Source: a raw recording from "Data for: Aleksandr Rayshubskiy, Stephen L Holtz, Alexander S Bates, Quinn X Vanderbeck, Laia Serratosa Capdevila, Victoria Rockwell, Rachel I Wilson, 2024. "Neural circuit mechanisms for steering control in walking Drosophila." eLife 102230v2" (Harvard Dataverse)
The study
The paper concerns steering control in walking Drosophila. This part of the deposit is volumetric two-photon imaging of the central complex: 177 trials from four experimental and four control flies.

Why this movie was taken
It is one trial of that collection, apparently made to image compass neurons while P-EN1 neurons are activated; not chosen for its content. Experimental fly 17, inferred to be tethered on a ball. Inferred from file labels: GCaMP6f (brighter when calcium rises) in E-PG neurons and the ATP-gated channel P2X2 in P-EN1 neurons; controls lack the P-EN1 driver. Top: green, channel 1 (inferred GCaMP6f); magenta, red detector, source unknown. Bottom: green dF/F of the same field, black-red-yellow-white for 0 to 3.7; F is each pixel's 20th percentile. 250 frames, 0.2421 s apart, 0 to 60.5 s. Pulses inferred to be pump puffs: 8.6, 22.1, 31.9, 56.0 s; substance (presumably ATP), dose and site unrecorded. Each frame averages 3 volumes of 16 planes, so depths overlap. Smoothed; no motion correction, so brain movement can change dF/F. Neuropil unnamed, possibly cut off by the field; orientation and scale unknown. Walking not shown.

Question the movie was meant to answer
Where and when does the green signal change during the trial, and is any change related to the puff times?

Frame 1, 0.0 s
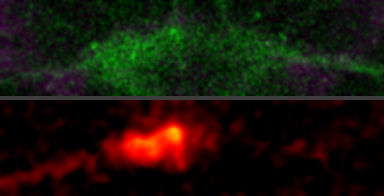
E-PG neurons are the fly's compass cells. Each links one wedge of the ellipsoid body to a glomerulus of the protocerebral bridge and sends a branch to the gall. In earlier work, mutual excitation, partly through P-EN partners, and broad inhibition confine their activity to one "bump" that tracks heading. P-EN1 neurons combine heading with turning signals and return to the ellipsoid body offset by about a wedge, so unequal left-right P-EN1 activity pushes the bump around. Here ATP, if that is what is puffed, should open P2X2 and depolarise P-EN1 cells, testing whether driving them relocates the compass signal. GCaMP6f reports E-PG calcium, so any effect would be seen in the cells downstream.

Before any puff, the E-PG population already holds a localised bump: dF/F is about 2 in one flank of the neuropil, reaching toward its middle, while the opposite flank is near baseline although it carries label. A single bump fits the ellipsoid body better than the bridge, where E-PG activity normally appears twice (PMC5440168). A thin process leaving the active side is also raised. It could be axons toward the gall, but this single frame cannot exclude a different brain position. Nor can it show whether the bump is stable or moving; the first puff comes at 8.6 s.

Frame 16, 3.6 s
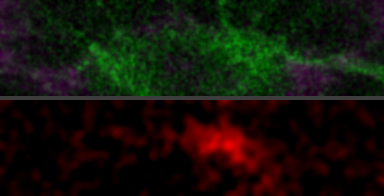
The compass signal moves without any puff, so the E-PG network is being driven by its own inputs. Within about 1.2 s the bump shifts from its starting flank across the midline: activity falls in the first wedges as it rises in their neighbours, as expected when a heading bump rotates. The fly is probably turning, with endogenous P-EN input pushing the bump, but walking is not shown. The labelled neuropil arches around a darker centre, further supporting the ellipsoid body.

From about 1.9 to 2.9 s almost no localised activity remains, then a weaker bump reappears by 3.6 s in the middle and the second flank. E-PG firing may have dropped, as bump amplitude can when flies stop, or the bump may have passed through wedges outside the field. The lateral process's signal disappears within one frame (0.24 s) while the bump persists, so brain movement explains it better than axonal calcium. Later shifts must be judged against this spontaneous motion.

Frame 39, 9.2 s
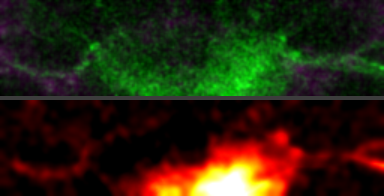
E-PG calcium surges within about 0.4 s of the first puff: it is already strong at 9.0 s along the cut-off edge and in the second flank, and by 9.2 s dF/F there reaches the top of the scale. That far exceeds the spontaneous bumps, so it probably reflects P2X2-driven P-EN1 cells exciting their E-PG partners. The response extends past the midline toward the first flank from the start, but the upper arch stays near baseline, so excitation remains localised, as network inhibition would keep it.

Before the puff, the bump swung back to the first flank by 4.6 s, returned through the middle to the second flank by 7.3 s, then had almost vanished by 8.3 s. It may already have been in unseen wedges, so a jump caused by the puff is not established.

Thin processes on both sides also brighten, the second side's as two strands. The reference channel does not shift at this moment, so displacement by the puff is a poor explanation, and calcium in E-PG axons running to the galls is more likely.

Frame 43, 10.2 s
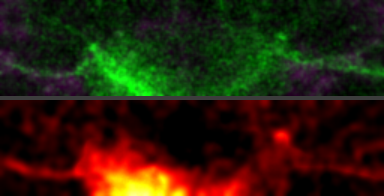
The strong E-PG bump does not stay where it appeared after the puff: it crosses to the first flank while remaining much brighter than the pre-puff bumps. E-PG calcium stays highest in the second flank until about 9.7 s as activity spreads through the middle. At 10.0 s two comparable lobes share the cut-off edge, and by 10.2 s the first flank dominates while the second has fallen to less than half. The centre of activity travels roughly a quarter of the ring in about 0.5 s, faster than the earlier spontaneous crossing.

A broad bump rotating along the cut-off edge explains this at least as well as one peak replacing another. E-PG bumps are about 100 degrees wide in other flies (PMC5440168), so one straddling the incompletely imaged wedges could look double, and GCaMP decay and frame averaging would add to that. P-EN1 drive, or a turn by the fly, could push it.

The upper strand of the second side's process dims with its flank, while the first side's process and a lower strand stay raised, as E-PG axons from different wedges would. The arch holds its position, so displacement is unlikely to explain the transfer.

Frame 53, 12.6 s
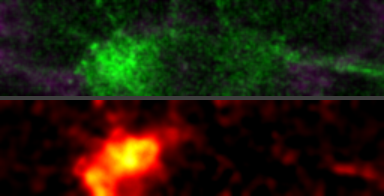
The E-PG bump stays in one sector for about two seconds, unlike its fast crossing before. Its calcium dips in the first flank by 10.9 s, then surges near the top of the scale by 11.4 s. A rebound cannot be lingering GCaMP decay, so these cells must have fired again, about 3 s after the puff. Lingering ATP, recurrent excitation or a turn by the fly could drive this.

From 11.9 s the peak moves away from the cut-off edge into the middle of the first flank, while the second flank stays near baseline. A compact, single bump fits ongoing competition. The flank's outer shoulder holds its place and the reference channel does not shift, so this is probably activity passing to neighbouring cells, continuing in the direction of the earlier crossing.

The first side's process fades by 11.4 s despite its flank's surge, while the lower strand of the second side's process stays raised. In known anatomy neighbouring E-PG wedges alternate between left and right projections (PMC9477501), so a bump in one flank need not light the process on its own side.

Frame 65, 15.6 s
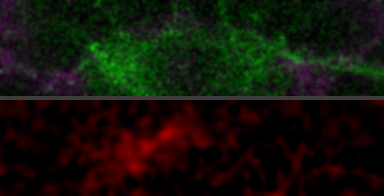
The E-PG population loses its strong drive, but the compass bump survives in the first flank. Calcium there falls steeply between 12.6 and 13.6 s, from dF/F near 3 to roughly half that, then levels off at about the pre-puff bump's height until 15.1 s. GCaMP decay alone should not produce such a plateau, so these cells probably kept firing at a lower rate. The large responses therefore end about 5 s after the puff, as expected if ATP is cleared or P2X2 desensitises, though a change in the fly's walking could also lower E-PG activity.

The weaker bump still moves: it sits toward the cut-off edge at 14.1 to 14.6 s, then extends toward the middle at 15.1 s, while the second flank stays near baseline. This resembles the spontaneous shifts before the puff, so ordinary turning input may be steering it again. By 15.6 s only a faint band remains, either because firing fell further or because the bump partly left the imaged wedges.

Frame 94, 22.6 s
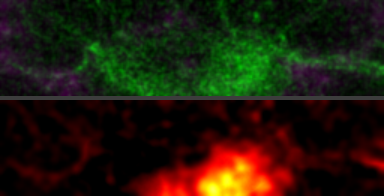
The E-PG network responds to the second puff much as it did to the first: calcium rises in the second flank and along the cut-off edge by 22.4 s, about 0.2 s after the puff, and nears dF/F 3 there by 22.6 s. The raw GCaMP signal rises there too while the arch holds its position, so displacement is a poor explanation.

Before the puff, E-PG activity was weak and unsteady: a faint band through the first flank and middle until 19.0 s, then a clearer bump (dF/F about 1.5) across the top of the arch at 20.6 to 20.9 s, then a modest bump back in the first flank from 21.3 s. That bump was still there in the last frame before the puff, and by 22.6 s its flank is near baseline, apart from activity along the cut-off edge. The active sector was therefore visible immediately before this puff, and the response arose elsewhere without a visible passage between, which strengthens the case for relocation left open after the first puff. Probably ATP drives a particular set of P-EN1 cells, whose E-PG partners win the competition. A spontaneous turn could still have carried the bump there, since a path covered within one frame would not be resolved.

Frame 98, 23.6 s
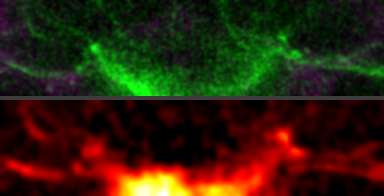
The E-PG network repeats its earlier sequence: the strong bump builds in the second flank, then moves to the first. Calcium in the second flank reaches the top of the scale by 22.8 s and spreads toward the middle by 23.1 s. Two bright lobes share the cut-off edge at 23.3 s, and by 23.6 s the lobe toward the first flank dominates. This handover comes about 1.5 s after the puff, close to its delay after the first puff, so a chance spontaneous turn is now a weaker explanation. P-EN1 drive could first recruit one set of E-PG cells and then push the bump onward, or the puff could make the fly turn.

The upper strand of the second side's process brightens with its flank and dims as the first side's strengthens, which again favours E-PG axonal calcium. A fine process above the first flank and spots at both shoulders brighten in the same frames. The reference channel stays still, so these are probably E-PG neurites filling with calcium rather than structures brought into view by a depth shift.

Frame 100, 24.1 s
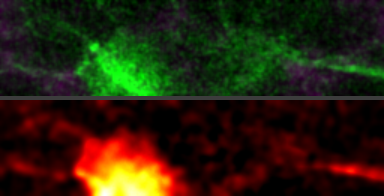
The E-PG network finishes the handover: the remaining lobe on the second-flank side collapses, and one strong bump advances into the first flank. By 23.8 s that second lobe has fallen from dF/F above 2 to below 1, and it is near baseline by 24.1 s, while the survivor stays near the top of the scale. By 24.1 s it reaches up to the first flank's outer shoulder. The lobe's half-time of about 0.2 s is as short as GCaMP6f's own decay, so firing there probably stopped almost at once, either because inhibition silenced those cells or because P-EN1 drive or a turn carried the bump onward, as after the first puff. The bright spot at the first shoulder keeps its place and the reference channel does not shift, so movement explains neither the fall nor the advance.

The lower strand of the second side's process brightens as the first side's process fades, although the bump is now in the first flank. That suits E-PG axons to the galls, because neighbouring wedges alternate between left and right projections (PMC9477501).

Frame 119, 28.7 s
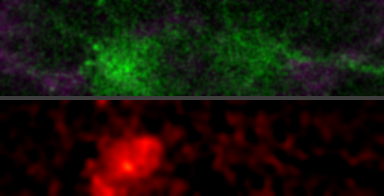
The E-PG network holds its bump in the first flank for over four seconds while the strong drive fades, and the second flank stays near baseline. Calcium there is still high at 27.2 s, then falls to dF/F near 1.5 by 27.9 to 28.4 s and slightly lower by 28.7 s. The large response thus ends 5 to 6 s after the puff, much as it did the first time, probably as ATP clears or P2X2 desensitises. The bump again survives at a modest level, so ordinary network excitation probably sustains it.

The bump also drifts away from the cut-off edge by 25.5 s and returns by 26.2 s. The brain does move briefly at 25.0 to 25.3 s, when the shoulder's bright spot and both side processes fade, so part of this is a change of view. The drift starts before that movement and outlasts it, however, so activity probably also shifts between neighbouring E-PG cells, as it did after the first puff. The fall in calcium begins before the next movement, at 28.4 s, so it is probably neural.

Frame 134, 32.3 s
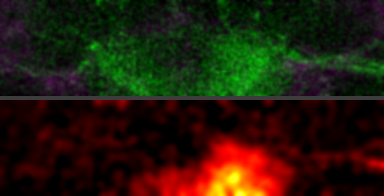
Just after the third puff, the E-PG bump moves to the second flank, as it did after the second puff, this time leaving a strong bump behind. Calcium in the first flank is high at 31.6 s and already falling by 31.8 s, although the brain also moves then. At about 32.1 s, in the frame spanning the puff's first moments, both flanks are weakly active with little along the edge between them. By 32.3 s the first flank is close to baseline while the second reaches dF/F near 3, with weaker activity along the cut-off edge toward the middle. The brain is back in place in both later frames, so displacement is a poor explanation. The two-sided frame favours a jump over a sweep along the edge, though averaging could hide a very fast rotation. Repeated arrival in one sector supports P-EN1 drive recruiting a preferred set of E-PG cells while inhibition silences the rest.

The lead-up matters too. The first-flank bump fades by 29.9 s, regrows at the cut-off edge by 30.6 s and reaches dF/F about 2.8 at 31.1 s, in raw signal too, about 9 s after the second puff. Walking-related input or residual ATP could drive this. Amplitude alone therefore does not mark a puff response; timing and location are better evidence.

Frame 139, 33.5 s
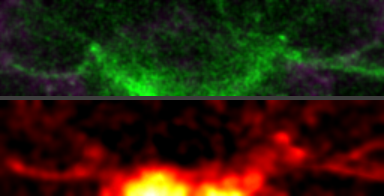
The E-PG network runs its two-step response a third time: the second-flank bump intensifies, then hands over to the first flank. Second-flank calcium climbs past the top of the scale by 32.6 s and stays there until 33.3 s. By then activity spreads along the cut-off edge with a second lobe toward the first flank, and by 33.5 s that lobe dominates, about 1.5 s after the puff, as twice before. The bump was nearly invisible before the first puff but in the first flank before the other two, so this shared course argues for puff-locked drive, though a stereotyped turn evoked by the puff would also fit.

Between the last two frames the lobes trade strength and both slide toward the first flank, and the dip between them is shallow. That fits a broad bump rotating past the cut-off wedges at least as well as one group of E-PG cells replacing another; calcium decay and the hidden wedges leave this open.

Both shoulder spots and the side processes brighten during the response while the reference channel stays still, so E-PG neurites are probably filling with calcium; a depth shift is not needed to explain them.

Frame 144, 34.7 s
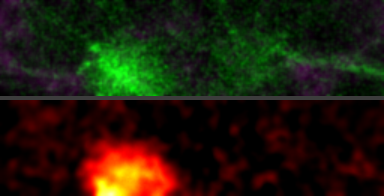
The E-PG network completes its third handover, again ending with one bump in the first flank. The second-flank lobe collapses by 33.8 s, from dF/F about 2.5 to about 1, while the first-flank lobe stays near dF/F 3. The fall's half-time of about 0.2 s is as short as GCaMP6f's own decay, so firing there probably stopped almost at once, through inhibition from the winning E-PG cells or because the bump moved on. The brain shifts slightly in that frame, so movement may exaggerate the drop.

The winner then stalls: its peak holds at the cut-off edge until 34.3 s, before moving farther into the first flank by 34.5 s. That advance comes about 2.6 s after the puff, later than after the second, so leaving the second flank and pushing the bump onward may be separate steps, the latter perhaps varying with turning. The broad spread toward the shoulder at 34.7 s is less certain, because the brain moves then: the shoulder spot and both side processes fade from dF/F as the arch blurs.

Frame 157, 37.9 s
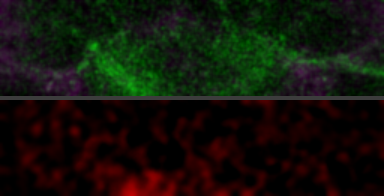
The E-PG network loses its strong drive a third time, on much the same schedule. Calcium in the first flank stays near dF/F 3 until 35.7 s, almost 4 s after the puff, then falls steadily to below 1 by 37.9 s. That two-second decline is slower than GCaMP6f decay alone should be, so firing probably tapers as ATP clears or P2X2 desensitises, though a change in walking could contribute. The second flank stays near baseline, so no rival bump replaces the fading one in view.

This time the bump does not settle at the dF/F 1.5 level seen after the earlier puffs. As it weakens, its remaining peak lies along the cut-off edge toward the middle, so it may be leaving the imaged wedges as well as losing firing. The apparent retreat at 35.7 s is uncertain because the arch sharpens then, suggesting a depth shift. From 36.4 s the arch and shoulder spot look similar while calcium keeps dropping, so the decline itself is probably neural.

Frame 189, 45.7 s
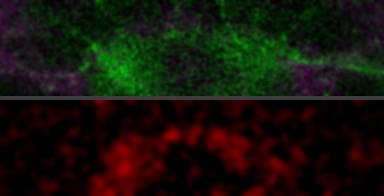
The E-PG network now runs without the strong drive, and its compass bump recovers, dissolves and wanders with no puff. Calcium regrows along the cut-off edge of the first flank by 38.6 to 38.9 s (dF/F about 1.5), so the fading bump had not been lost. It then swings weakly along the edge into the second flank at 39.4 to 39.6 s and back, peaking in the first flank at dF/F about 2 at 40.1 s, well below the strongest post-puff peaks, before falling to a faint trace by 41.8 s. This spontaneous rise, about 8 s after the puff, probably reflects recurrent excitation and walking-related input, although residual ATP is possible. The swing and return in little more than a second resemble a bump following small turns.

Weak activity then lies near the top of the arch until 43.0 s and in the second flank at 44.5 s, compatible with a dim bump rotating slowly, unlike the post-puff handovers. By 45.7 s low calcium outlines much of the arch, strongest in the first flank. E-PG activity may have broadened, or a moving bump may be averaged across volumes. The brain shifts slightly at that moment, so a change of view may contribute.

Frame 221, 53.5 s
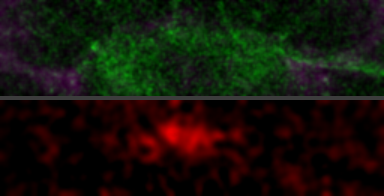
The E-PG network steers its compass bump without a puff, apparently around most of the ring. Activity outlining the arch gives way by 46.9 s to one compact bump in the first flank, so any broadening at 45.7 s was brief. The bump then slides along the cut-off edge toward the middle by 48.4 s. After that, only weak calcium remains in the second flank at 49.6 to 50.8 s. A stronger bump (dF/F about 1.6) lies across the top of the arch on the second-flank side at 52.2 s, and by 53.5 s a dimmer one is centred nearer the first flank.

This order suggests rotation through partly hidden wedges and strengthens the ellipsoid-body reading. Its direction along the cut-off edge is opposite to the post-puff handovers, as endogenous turning input might produce. Walking is not shown, and the dim phase leaves the path unresolved. The reference channel is steady at 52.2 s, so that peak is probably neural, but the brain moves at 52.8 to 53.3 s, which may exaggerate the bump's fading then.

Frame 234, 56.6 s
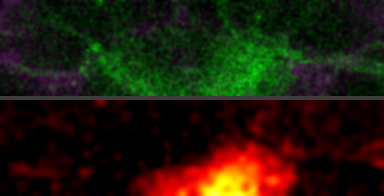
The fourth puff again brings the E-PG bump to the second flank, so all four puffs are followed by strong activity in the same sector. Calcium rises together in the second flank and along the cut-off edge by 56.4 s. By 56.6 s dF/F in the second flank reaches nearly 3, extends along the cut-off edge through the middle, and rises in the raw GCaMP signal too, while the first flank is near baseline. This supports puff-locked recruitment of particular E-PG cells, probably through P-EN1, with inhibition silencing the rest; a stereotyped evoked turn remains possible.

Beforehand, the bump left the arch's top, faded, and regrew in the first flank to dF/F near 1.1 by 55.6 s, apparently completing the spontaneous circuit begun at 46.9 s. Continuing that way would also lead along the cut-off edge to the second flank, so the puff might have sped an ongoing rotation. The first-flank bump has already weakened at 56.1 s, so its decline may precede the drug's effect. The brain shifts slightly at 56.4 to 56.6 s, too little to produce so large a change.

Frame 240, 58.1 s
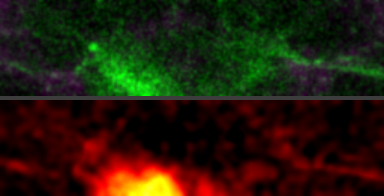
The E-PG network runs its two-step response a fourth time, from second flank to first. Second-flank calcium passes the top of the scale at 56.9 to 57.3 s; two weaker lobes share the cut-off edge at 57.6 and 57.8 s, and by 58.1 s the first flank is near dF/F 3 while the second has fallen to about 1. This return reverses the earlier spontaneous circuit, so the puff did not simply speed that rotation on; P-EN1 drive, or an evoked turn, probably pushes the bump back.

The switch completes about 2 s after the puff, slightly later than before. Both lobes also weaken together before the first flank surges, so simple reciprocal competition is not the whole account: total firing may have dipped, or the bump's peak may have passed through hidden wedges along the cut-off edge. The reference channel is steady throughout, so movement does not explain the dip or the switch. The second shoulder's spot brightens and fades with its flank, as E-PG neurites leaving those wedges would.

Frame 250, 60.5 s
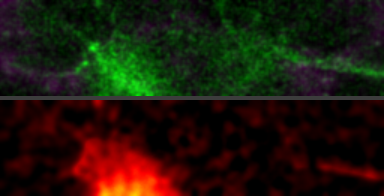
The E-PG network completes its fourth handover and holds one bump in the first flank as the strong drive begins to fade. By 58.6 s, about 2.6 s after the puff, activity has advanced from the cut-off edge toward the outer shoulder, with raw GCaMP rising there while the shoulder spot keeps its place. The second flank stays near baseline, so inhibition probably still suppresses rivals.

Peak calcium falls from dF/F about 3 at 58.3 to 58.6 s to roughly 2 by 59.3 s, then fluctuates without a clear further decline. Firing probably tapers as ATP clears or P2X2 desensitises, but the movie ends 4.5 s after the puff, before full decay. The bump slips back toward the edge by 60.5 s with the reference channel still, so activity probably shifts a little between neighbouring cells.

All four puffs were thus followed by second-flank activity, then transfer to the first flank, unlike the variable spontaneous motion. In two trials from control flies without the P-EN1 driver, puffs brought no consistent change in E-PG activity, which favours P-EN1 over the puff itself. This trial still cannot separate direct P-EN1 drive from a turn that it evokes; walking records are needed.

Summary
E-PG neurons hold the fly's heading estimate as a calcium bump, which in earlier work is kept compact by excitation and inhibition and moved by P-EN input. Here the bump, probably in the ellipsoid body, moved without any puff: it crossed between flanks before 8.6 s, faded and regrew repeatedly, and apparently circled the ring between 46.9 and 55.6 s. After all four puffs calcium rose in the second flank within about 0.2 to 0.4 s and was strong there by 9.2, 22.6, 32.3 and 56.6 s. The bump then moved along the cut-off edge to the first flank about 1.5 to 2 s after each puff (10.2, 23.6, 33.5, 58.1 s), passing through a broad or two-lobed stage. ATP-driven P-EN1 cells probably recruit particular E-PG partners while inhibition silences rivals. The strong activity faded over roughly 4 to 6 s after the first three puffs, leaving a modest bump at 28.7 s but only weak activity at 15.6 s and 37.9 s. At 60.5 s it was still strong. Strands of the lateral processes followed one flank or the other, as E-PG axons to the galls would.

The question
Largely answered. E-PG calcium changes throughout the trial, mainly along the arch and its cut-off edge. The puff-related part is a repeated course, second flank then first (9.2 to 10.2, 22.6 to 24.1, 32.3 to 33.8 and 56.6 to 58.1 s). Four repeats make coincidence unlikely, and in another trial of this fly all five puffs were also followed by strong second-flank activity. Two trials from control flies without the P-EN1 driver showed no consistent puff-locked change, which argues against a purely mechanical effect, although their fields and puffs need not match these. Amplitude alone is poorer evidence, because dF/F also reached about 2.8 at 31.1 s, before the third puff. The movie cannot separate direct P-EN1 drive from a puff-evoked turn without walking records. Brief brain movements (25.0 to 25.3, 31.6 to 31.8, 34.7 and 52.8 to 53.3 s) distort some frames but do not accompany the main responses; hidden wedges leave the bump's path partly unresolved.

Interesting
First, the response has two stages. The arrival in the second flank looks like a jump: after the third puff both flanks were active together with little between them (about 32.1 s). The departure looks more like a fast rotation, roughly a quarter of the ring in about 0.5 s. I am fairly confident of the sequence, not its cause. The second stage is not obligatory: in the other trial the bump reached the first flank after three of five puffs and stayed in the second flank after two. Puffing at varied starting headings, in darkness, with the whole ring imaged and walking recorded, would test it.

Second, strong calcium returned late, about 3 s after the first puff (11.4 s) and 9 s after the second (31.1 s). Residual ATP, recurrent excitation or walking could sustain it. Confidence is moderate; vehicle puffs, a co-released dye and walking records would help.

Third, the unprompted bump sometimes nearly vanished (1.9 to 2.9 s, 41.8 s) or outlined the arch (45.7 s). The network may lower or broaden its activity when the fly stops. Confidence is low, given small brain movements at 41.5 and 45.7 s and hidden wedges; motion-corrected imaging of all wedges with walking speed would test this.

